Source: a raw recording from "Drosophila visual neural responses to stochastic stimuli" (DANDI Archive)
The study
The authors altered ion channel expression in single cell types of the fly's motion-detection circuit and imaged neurons by two-photon microscopy during visual stimuli, to ask how input timing affects speed tuning. T4 (light edges) and T5 (dark edges) are direction-selective; Tm3 is one of T4's excitatory inputs.

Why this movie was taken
It is one of many recordings made to compare manipulated flies with controls. By its label (T4T5_GC6f_Tm3), this living female is a genetic control: Tm3 driver, no manipulation. T4 and T5 in the optic lobe carry GCaMP6f, brighter when calcium rises. Left: fluorescence, fixed contrast. Right: change from each pixel's 25th percentile in this clip (dF/F, -40.3% black to +484.3% white; dim pixels damped). The clip covers 0 to 59.69 s in 195 frames, each averaging 4 raw frames (about 0.31 s, assuming 13 Hz; the series header says 3 Hz), and only 780 of 12762 raw frames. Smoothed 1 px, enlarged 2x; scale not recorded; may be rotated or mirrored. Stored frames seem already motion-corrected, so black margins and jumps can occur; stripes or uniform flicker are probably stray stimulus light. Stimulus identity and times are not stored. The clip was not chosen for its content and may be uneventful.

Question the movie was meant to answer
Does calcium in T4 and T5 neurons of this control fly change during the session, and if so where and when?

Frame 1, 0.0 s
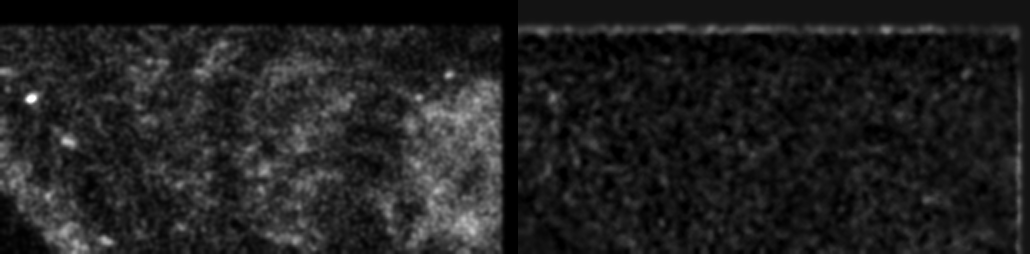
T4 and T5 are small columnar neurons that compute the direction of motion in the fly's optic lobe. T4 dendrites in the innermost medulla collect light-edge signals from inputs including Tm3, while T5 dendrites in the first lobula layer collect dark-edge signals. From other work, each cell compares signals from neighbouring points in space that arrive with different delays, so motion in its preferred direction depolarises it and opens voltage-gated calcium channels. Its axon ends in one of four lobula plate layers, each tuned to one direction. Changing ion channels in an input such as Tm3 could shift that timing and thus speed tuning; this control fly shows how the circuit behaves unaltered.

At the start, T4 and T5 are near resting calcium. GCaMP6f outlines a dense, fairly even neuropil on one flank, an oblique band at the opposite corner, and fainter, patchy processes between them. These are probably dendritic and axonal layers, but the view does not identify which. The change map is low and grainy throughout, with no layer or column standing out; its bright rim is a registration edge, not activity. The few intense puncta barely exceed their own baseline, so they probably reflect concentrated indicator or autofluorescence rather than firing.

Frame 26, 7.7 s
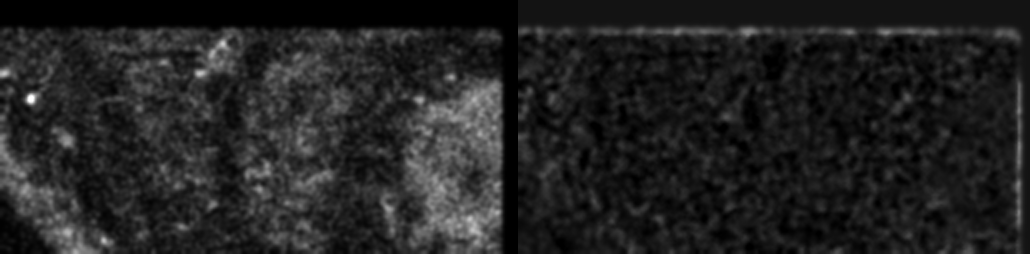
T4 and T5 stay near resting calcium through these first eight seconds. No layer or group of columns brightens and then decays in the change map. The faint patches, including those along the edge of the dense neuropil, come and go from moment to moment without spreading, so they do not count as responses. The crisper look of the oblique band and some patchy processes is probably slight movement of the living brain through the focal plane, since dF/F does not rise with it.

A strong response should have been detectable: in other work, GCaMP6f signals in these cells last long enough to survive 0.3 s averaging. T4 and T5 are also known to fire little without motion in their preferred direction. The quiet therefore fits a period without effective motion, but weak or very local signals could be lost in the noise, and the stimulus is unknown.

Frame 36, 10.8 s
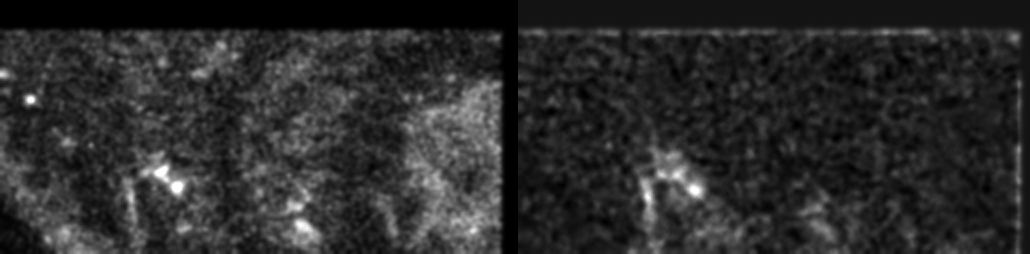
A small group of T4 or T5 processes now shows the first clear calcium rise of the clip. Through 10.2 s these cells stay at rest, and by 10.8 s GCaMP6f fluorescence in a thin process and a neighbouring cluster of swellings, between the oblique band and the dense neuropil, has climbed to several times baseline. A second patch nearby, toward the dense neuropil, rises more weakly, while both of those larger structures stay near rest.

The onset, within about 0.6 s, fits excitatory input depolarising the cells and opening voltage-gated calcium channels. The swellings may be presynaptic boutons, where calcium would drive transmitter release.

The whole field has also been brightening since about 9 s, by much the same amount in bright and dim tissue. That is stray display light rather than calcium, so the screen was probably growing brighter, as when a light edge sweeps over it. Motion of such an edge through the small part of the view these columns serve would explain a local response. T4 prefers light edges in other work (PMC7069908), so T4 is the likelier source; spontaneous activity is now a weaker explanation.

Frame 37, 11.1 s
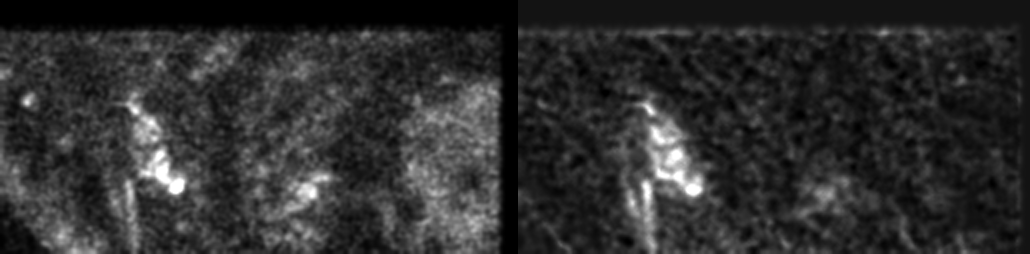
The calcium rise is still growing and now takes in more T4 or T5 processes. Within 0.3 s, GCaMP6f brightens in a chain of swellings running away from the oblique band's edge of the field, up to a thin bent process at its far end, and a second thin process appears parallel to the first. The swellings and process that were active at 10.8 s stay in place and remain bright, so this is added calcium rather than tissue moving through focus.

The parallel process suggests that at least one more cell has joined, perhaps as motion reached the inputs of a neighbouring column. But the far swellings were already faintly raised at 10.8 s, so some of the apparent spread may be calcium building up in the same arbors, and one 0.3 s step cannot separate these. The weaker patch toward the dense neuropil stays modestly raised, while the dense neuropil and oblique band show no clear response. Activity is therefore still confined to a few processes.

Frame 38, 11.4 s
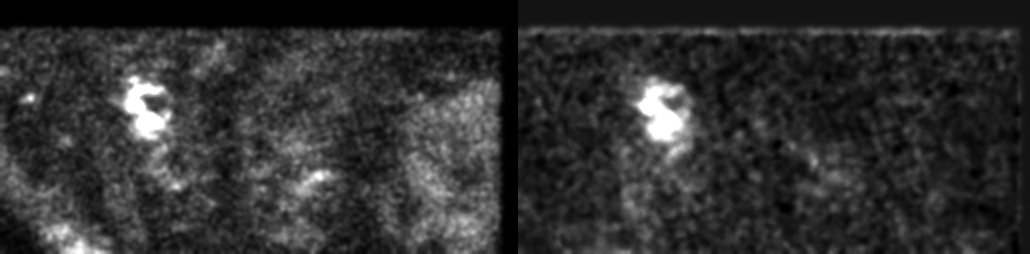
Strong T4 or T5 calcium is now concentrated in one compact arbor at the far end of the earlier chain, where GCaMP6f reaches the top of the dF/F scale, nearly six times baseline or more. Its lobed, curled shape could be an axon terminal or a tight dendritic tuft. The parallel thin processes and the swellings nearer the oblique band have fallen to about a third to two fifths of their 11.1 s rise but are still active.

This is not one signal travelling along an axon, since depolarisation would cross such a distance within milliseconds. An edge driving neighbouring columns in turn fits better. A loss of this size in 0.3 s suits GCaMP6f, whose dendritic signals in other neurons halve in roughly 0.3 s (PMC5138832).

The end of the oblique band nearest the field's edge joins in, rising by more than half of its baseline while the rest of the band stays quiet. A depth shift should not pick out one stretch of the band, so this is probably calcium in T4 or T5 neurites there. The weaker patch toward the dense neuropil is fading.

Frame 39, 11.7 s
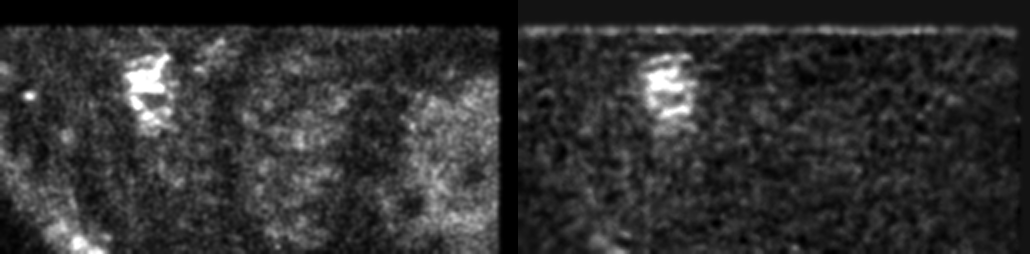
Calcium among the T4 or T5 processes has moved on again, further along the path it has followed since 10.8 s. Its brightest part now lies beyond the middle of the earlier lobed arbor, whose nearer half has dimmed but still glows at well over half of its previous rise. The parallel bars are probably separate fixed branches of one or more terminals, since the arbor behind them fades in place.

The handover from swellings to arbor to the next branches, in 0.3 s steps, fits an edge driving successive columns, each with its own brief rise and decay. A drifting particle would not leave such fading outlines behind it.

The weaker patch beside the dense neuropil has gone quiet at its first position, but a faint rise lies further along that strip, in the same direction. One edge could drive matching columns in both strips. The end of the oblique band nearest the field's edge stays raised by more than half. The dense neuropil stays at rest.

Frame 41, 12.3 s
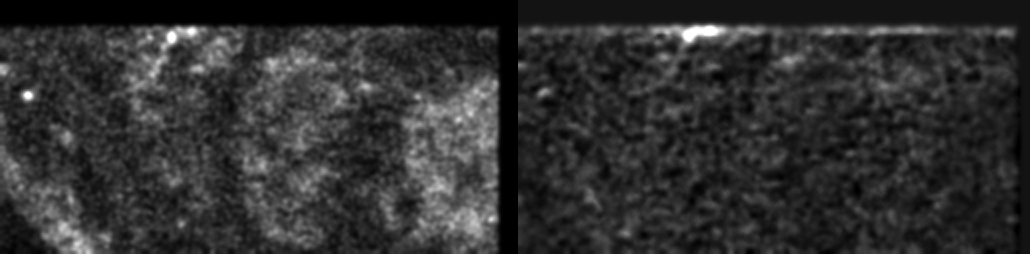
The active T4 or T5 arbor returns almost to rest within 0.6 s, while calcium rises in processes just beyond it at the edge of the imaged tissue. At 12.0 s the lobed arbor keeps only a dim glow and one bright oblique branch. By 12.3 s that branch is a faint thread leading to two intense puncta at the margin. The registration rim inflates dF/F there, but the puncta are also bright in raw GCaMP6f fluorescence.

The arbor's faint outline stays in place after the bright signal has passed, and its residual glow fades over successive frames. Both point to fixed processes lighting up in turn. Since neighbouring columns view neighbouring points in space, an edge crossing part of the fly's view would produce this one-way sequence from 10.8 s. It runs while stray display light climbs, which favours a light edge and hence T4. The oblique band's active end decays alongside, and the patchy strip has a weak rise nearer the margin. The dense neuropil stays at rest.

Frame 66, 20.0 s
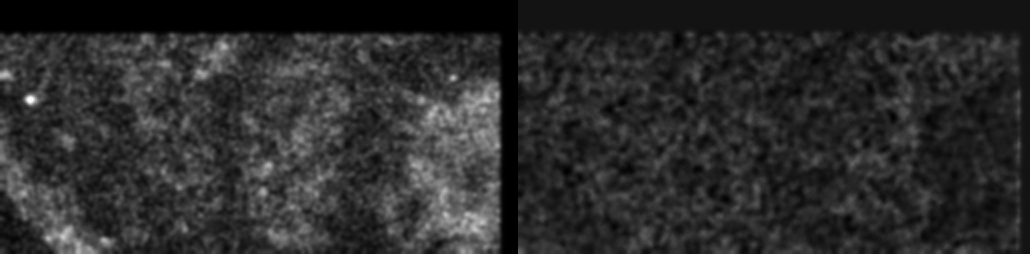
The T4 or T5 processes that were active from 10.8 s are back at rest by 13.5 s and stay quiet to 20.0 s. The two intense puncta at the tissue margin vanish from both GCaMP6f fluorescence and dF/F within 1.2 s. Their position remains inside the field, so the registration shift did not crop them out, and that time is enough for calcium to be cleared and for GCaMP6f to decay.

The silence comes while stray display light holds steady at its raised level, adding about as much again as the dimmest tissue showed at the start. This uniform light lifts the grain of the change map and leaves the dense neuropil looking darker, because the same addition is a smaller fraction of brighter tissue. The faint rise bordering the dense neuropil at 20.0 s is therefore not a response.

Sustained brightness without motion evidently does not drive these cells, as expected of motion detectors. The earlier calcium appeared only while the light was changing, which supports a moving light edge as its cause.

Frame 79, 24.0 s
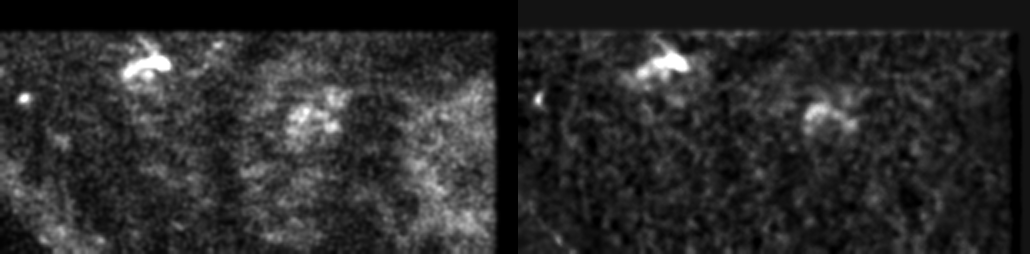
T4 or T5 cells become active again after resting until 22.2 s, and this time the activity sweeps along two well-separated parallel strips of processes. At 22.8 s, GCaMP6f brightens in a thin oblique neurite and its beaded end, and in swellings of the patchy strip, both near the oblique band's edge of the field. By 23.4 s the signal lies midway along both strips, and those first sites are fading. At 24.0 s it reaches an intense branched arbor near the opposite margin, at the top of the dF/F scale, and a ring of swellings in the patchy strip.

This matches the direction of the 10.8 to 12.3 s sequence, but stray display light is now falling, from about 20 s. A dark edge crossing the view the same way is the likely drive, which would make these mainly T5 cells, since T5 prefers dark edges in other work (PMC7069908). The patchy strip responds more strongly than before and the strip nearer the oblique band less. Unlike at 11.4 s, the oblique band's end near the field's edge stays at rest. A slight tissue shift at 24.0 s explains the rise at the fixed punctum, but not these arbors. The dense neuropil stays at rest.

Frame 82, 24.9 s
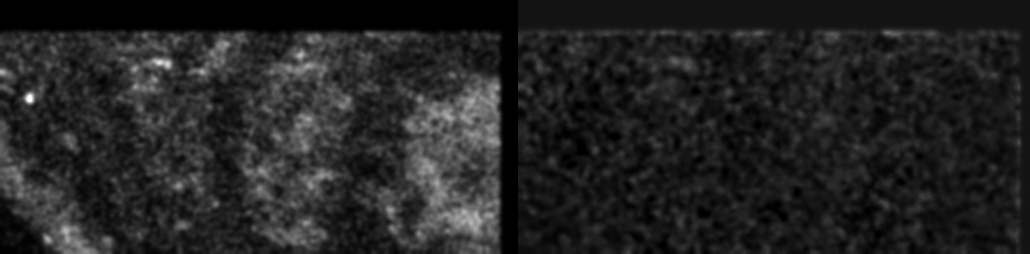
The active T4 or T5 processes decay over 0.9 s, as the second sweep runs out at the edge of the imaged tissue. The branched arbor fades in place: by 24.3 s only a bulb at one end remains intense beside a dim limb, by 24.6 s about a quarter of the peak rise is left, and by 24.9 s about a sixth, which the change map barely shows. That fits calcium clearance and GCaMP6f decay in a fixed neurite, with the bulb perhaps a bouton or branch point that held more calcium.

In the patchy strip, the ring of swellings dims by 24.3 s into a weak, diffuse rise lying further toward the same margin, and a faint patch reaches that margin at 24.6 s. This probably continues the one-way sequence into later columns, though the signal is weak. A small tissue shift also ends the fixed punctum's apparent rise.

Stray display light drops almost to its starting level by 24.9 s, so the dark edge has probably almost finished crossing the screen. The dense neuropil stays at rest.

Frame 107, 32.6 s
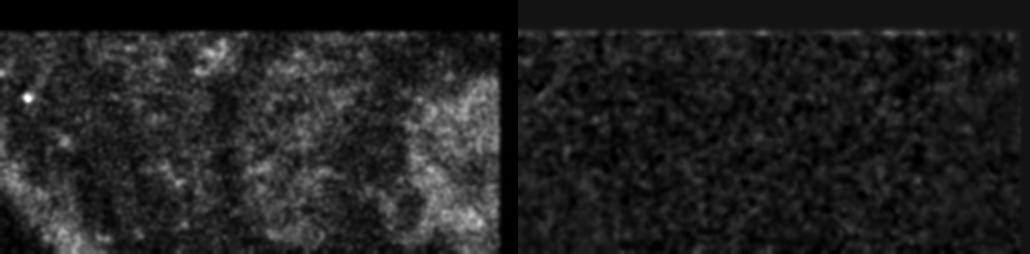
T4 and T5 rest again for about seven seconds after the second sweep. The last faint dF/F rise, in the branched arbor's neighbourhood near the tissue margin, is barely detectable at 26.2 s and lost in noise by 27.4 s. The arbor's raw GCaMP6f signal fades with it. This slow tail fits leftover calcium being cleared and the indicator releasing its calcium in neurites that stay in place.

The patchy strips and dense neuropil keep their resting fluorescence without a matching dF/F rise, and stray display light stays low, so a steady dark screen drives these cells no better than the steady bright one did.

At 32.0 s one fine oblique neurite between the fixed punctum and the tissue margin breaks the silence. Its calcium signal roughly doubles or more, well above noise, and has mostly faded by 32.6 s. The display light begins to rise at the same moment, so this may be an early response to the next light edge, from a cell viewing the side where it enters. The two main sweeps began 12 s apart, which hints at a rhythm but cannot establish one.

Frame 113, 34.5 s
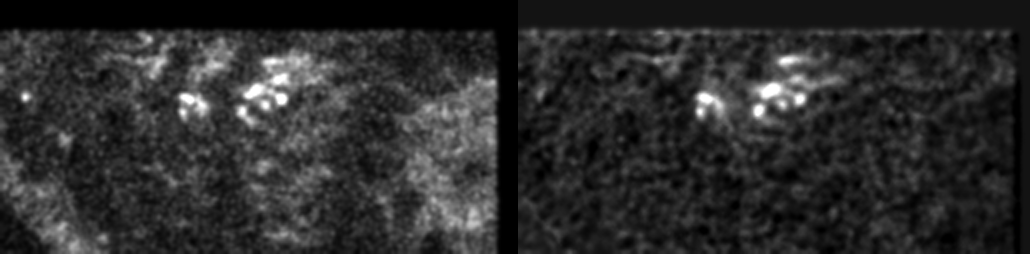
T4 or T5 cells respond a third time, but now calcium spreads inward from the tissue margin where both earlier sweeps ended. After rest through 33.5 s, one swelling near that margin brightens faintly at 33.8 s. By 34.2 s it is joined by stronger swellings and two thin, roughly parallel processes. By 34.5 s GCaMP6f also lights a cluster of bouton-like swellings further in, plus a hooked group in a neighbouring strip toward the oblique band. Sites first active at 34.2 s stay bright in place while new ones join, so fixed neurites are being recruited.

Away from the margin, these are not the strips used before. They lie between the two that responded in the earlier sweeps, which stay largely quiet. Different cells, tuned to the opposite direction, are probably answering an edge that crosses the view the other way. In other work T4 and T5 axons sort by preferred direction into four adjacent lobula plate layers (PMC5582866), and these adjacent strips look like such layers.

Stray display light is rising, which points to a light edge and to T4. The three onsets are 11 to 12 s apart, so repeated stimulus presentations look likely. The dense neuropil stays near rest.

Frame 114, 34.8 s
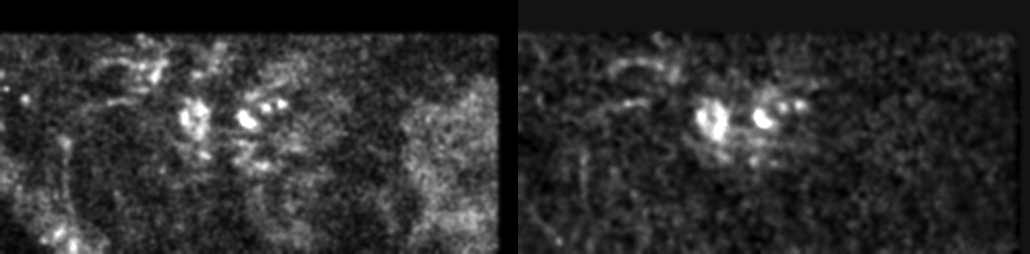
The third sweep moves further inward, away from the tissue margin, in both inner strips of T4 or T5 processes. In the strip nearer the oblique band, GCaMP6f fills the hooked group of 34.5 s into a nearly closed ring of swellings. In the other, calcium is now concentrated in one curved swelling with two smaller puncta, while the elongated process nearer the margin has dropped to about a quarter of its peak rise. Weaker rises just ahead of both groups suggest that the next columns are being recruited, as an edge crossing the view would do.

Thin arched processes nearer the oblique band also light up, with a straight neurite that leads toward the same end of the band that responded in the first sweep. That end is itself up by about a third. These signals rise together and were absent in the sweep during falling light. They are therefore probably calcium in T4 neurites: the band could be the dendritic layer, in medulla layer 10, and the thin processes axons leaving it, though the anatomy is not proved. The dense neuropil stays at rest.

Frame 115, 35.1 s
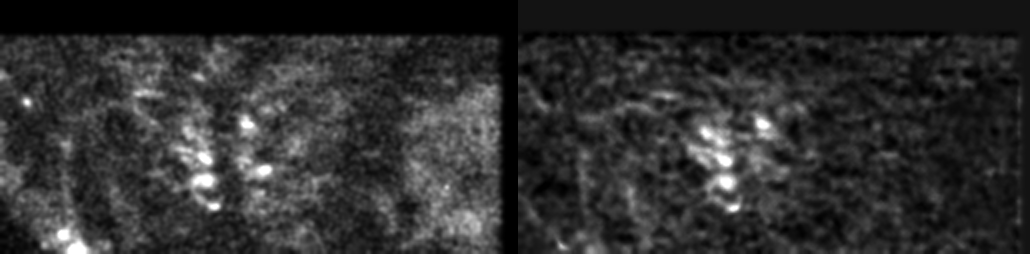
The third sweep advances again, most clearly in the inner strip of T4 or T5 processes nearer the oblique band. Calcium has moved on from the ring of swellings, which keeps about two fifths of its rise, and now fills a chain of bouton-like swellings further from the tissue margin, ending in a small curved process. The nearest of these swellings lies about where a weak rise appeared just ahead of the ring at 34.8 s, which supports that rise as early recruitment of the next column. The ring's loss is what GCaMP6f decay would give in 0.3 s.

The neighbouring strip advances too, if more weakly: its curved swelling shrinks to one bright spot and the puncta nearer the margin fade, while a swelling further in roughly doubles its fluorescence.

The oblique band's active end peaks now, three quarters above baseline, and the straight neurite joining it brightens as well. Two thin processes beside the strips also begin to rise, where a pair was active at 11.1 s. Tissue shifts slightly, but these rises are local and belong to the response. The dense neuropil stays at rest.

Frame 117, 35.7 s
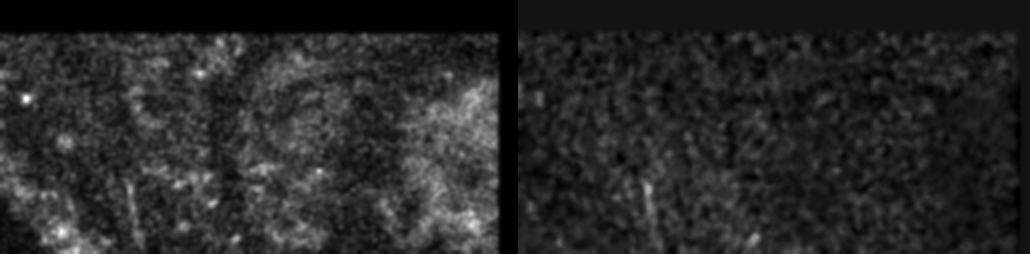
The third sweep runs out as T4 or T5 calcium reaches the oblique band's edge of the field, where both earlier sweeps began. By 35.4 s the chain of swellings has dimmed from its margin end first, leaving its small curved process bright, while a new punctum lights up further along. By 35.7 s both inner strips are near rest, with only a faint trace of that punctum. This completes a path opposite to the first two, which strengthens the idea of an edge crossing the view in the reverse direction.

The oblique band's active end decays in step, from about half above baseline at 35.4 s to near rest at 35.7 s, so calcium clearance explains its dimming without a change of depth. The thin straight process near the band, one of a pair that has been raised since 35.1 s, outlasts the swellings. It lies where the thin processes lit up in the first sweep but stayed silent in the second. It is probably late activity in a T4 neurite, perhaps an axon carrying the same light-edge response. The dense neuropil stays at rest.

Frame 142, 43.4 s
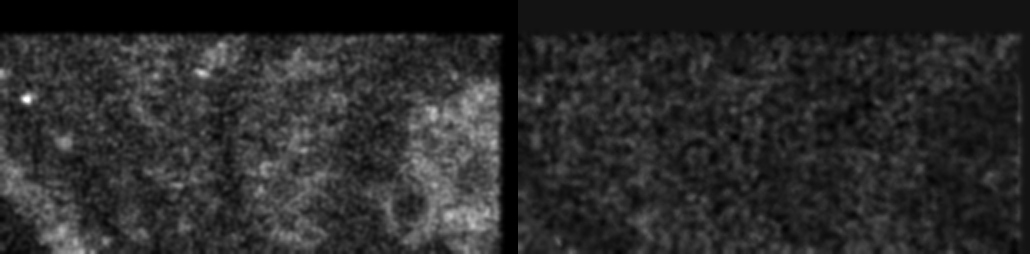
T4 and T5 rest again for nearly eight seconds after the third sweep. The thin straight process near the oblique band is gone from both GCaMP6f fluorescence and dF/F by 36.9 s, and the strip swellings have dimmed to their resting texture. A loss within 1.2 s fits calcium clearance and indicator decay. From then to 43.4 s, no column or strip rises above noise.

Stray display light meanwhile settles at the same raised level as between 13.5 and 20 s, which accounts for the paler grain of the change map. The cells are therefore silent in front of a bright, unchanging screen, as they were after the first sweep, and need moving contrast rather than brightness.

The fixed puncta, patchy strips and oblique band remain in view, so large tissue movement is unlikely to be hiding a response. A round unlabelled gap in the edge of the dense neuropil becomes clearer at 43.4 s without a dF/F change there; it may be a trachea or unlabelled neurites.

If presentations repeat about every 12 s, another sweep would be due at about 45 to 46 s.

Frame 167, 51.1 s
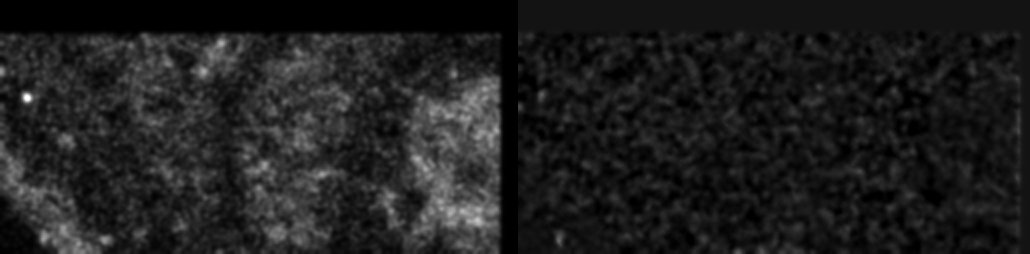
T4 or T5 cells respond a fourth time, on the schedule suggested at 43.4 s. A small patch at the tissue margin where the third sweep began brightens weakly at 45.8 s. Over the next two seconds calcium moves steadily inward through successive swellings of the two inner strips, is well inside by 47.4 s, and reaches the oblique band's edge of the field at 47.7 to 48.0 s. The order and strips are those of the third sweep, so an edge moving in the same direction, and cells with the same tuning, are probably involved.

Stray display light falls from about 44 s to 50 s, which points this time to a dark edge and T5. As in the 22.8 s sweep under falling light, the oblique band's end stays at rest and the paired thin processes are silent. Instead an elongated neurite beside the band brightens, peaking at 47.4 s.

All are back at rest by 48.6 s and stay quiet to 51.1 s. Onsets 11 to 12 s apart, alternating with rising and falling light, make repeated presentations the best explanation. The change map ends darker because stray light has gone; the dense neuropil, without a clear response, has also dimmed slightly, probably by bleaching.

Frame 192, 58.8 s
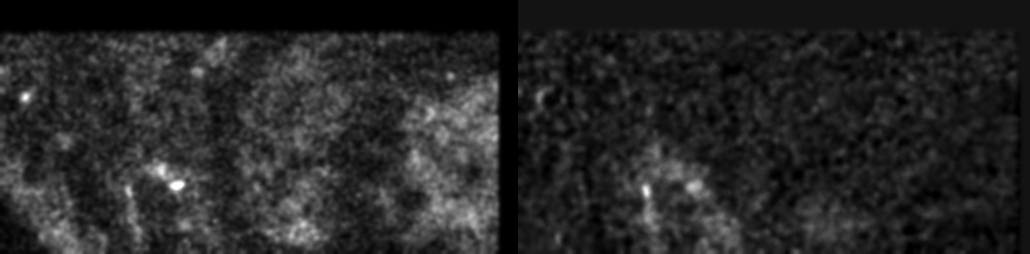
T4 or T5 cells respond a fifth time, after resting from 51.1 through 57.5 s. By 58.8 s GCaMP6f has brightened in a thin process and an adjoining arch of bouton-like swellings near the oblique band's edge of the field. A weaker, broader rise appears in the patchy strip toward the dense neuropil. These are the two outer strips, in the place where the first two sweeps began, and the inner strips of the third and fourth sweeps are silent. The cells tuned to the first direction are therefore probably active again, as calcium enters through voltage-gated channels.

Stray display light has been rising since about 56.5 s, so the drive is probably a light edge and the cells T4. The onset comes 48 s after the first, with much the same pattern of active processes, as expected if a fixed stimulus sequence is starting over. It falls about 13 s after the fourth because an edge travelling this way reaches these columns later in its crossing.

The fixed punctum shifts and dims slightly, but tissue movement is too small to create a new arch of swellings while the dense neuropil stays near rest.

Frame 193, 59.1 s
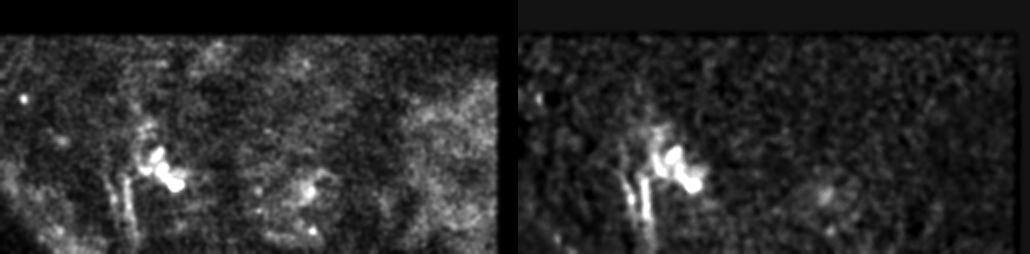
The fifth response strengthens sharply in T4 or T5 cells. Within 0.3 s, the thin process and adjoining swellings that were modestly active at 58.8 s reach the top of the dF/F scale, and GCaMP6f also brightens strongly in raw fluorescence. A second thin process lights up alongside the first, as at 11.1 s, so at least one more neurite, perhaps from a neighbouring column, has probably been recruited.

Fainter branches beyond the swellings, further from the oblique band's edge of the field, are rising while a weak patch nearer that edge fades. Growth here, rather than decline, favours a sweep starting at this end, as in the first two, though one step cannot settle the direction. In the patchy strip, the broad rise narrows to a weak local cluster.

The tissue shifts slightly and some focus change is possible, but the brightest end swelling stays in place as its calcium rises. The dense neuropil stays at rest.

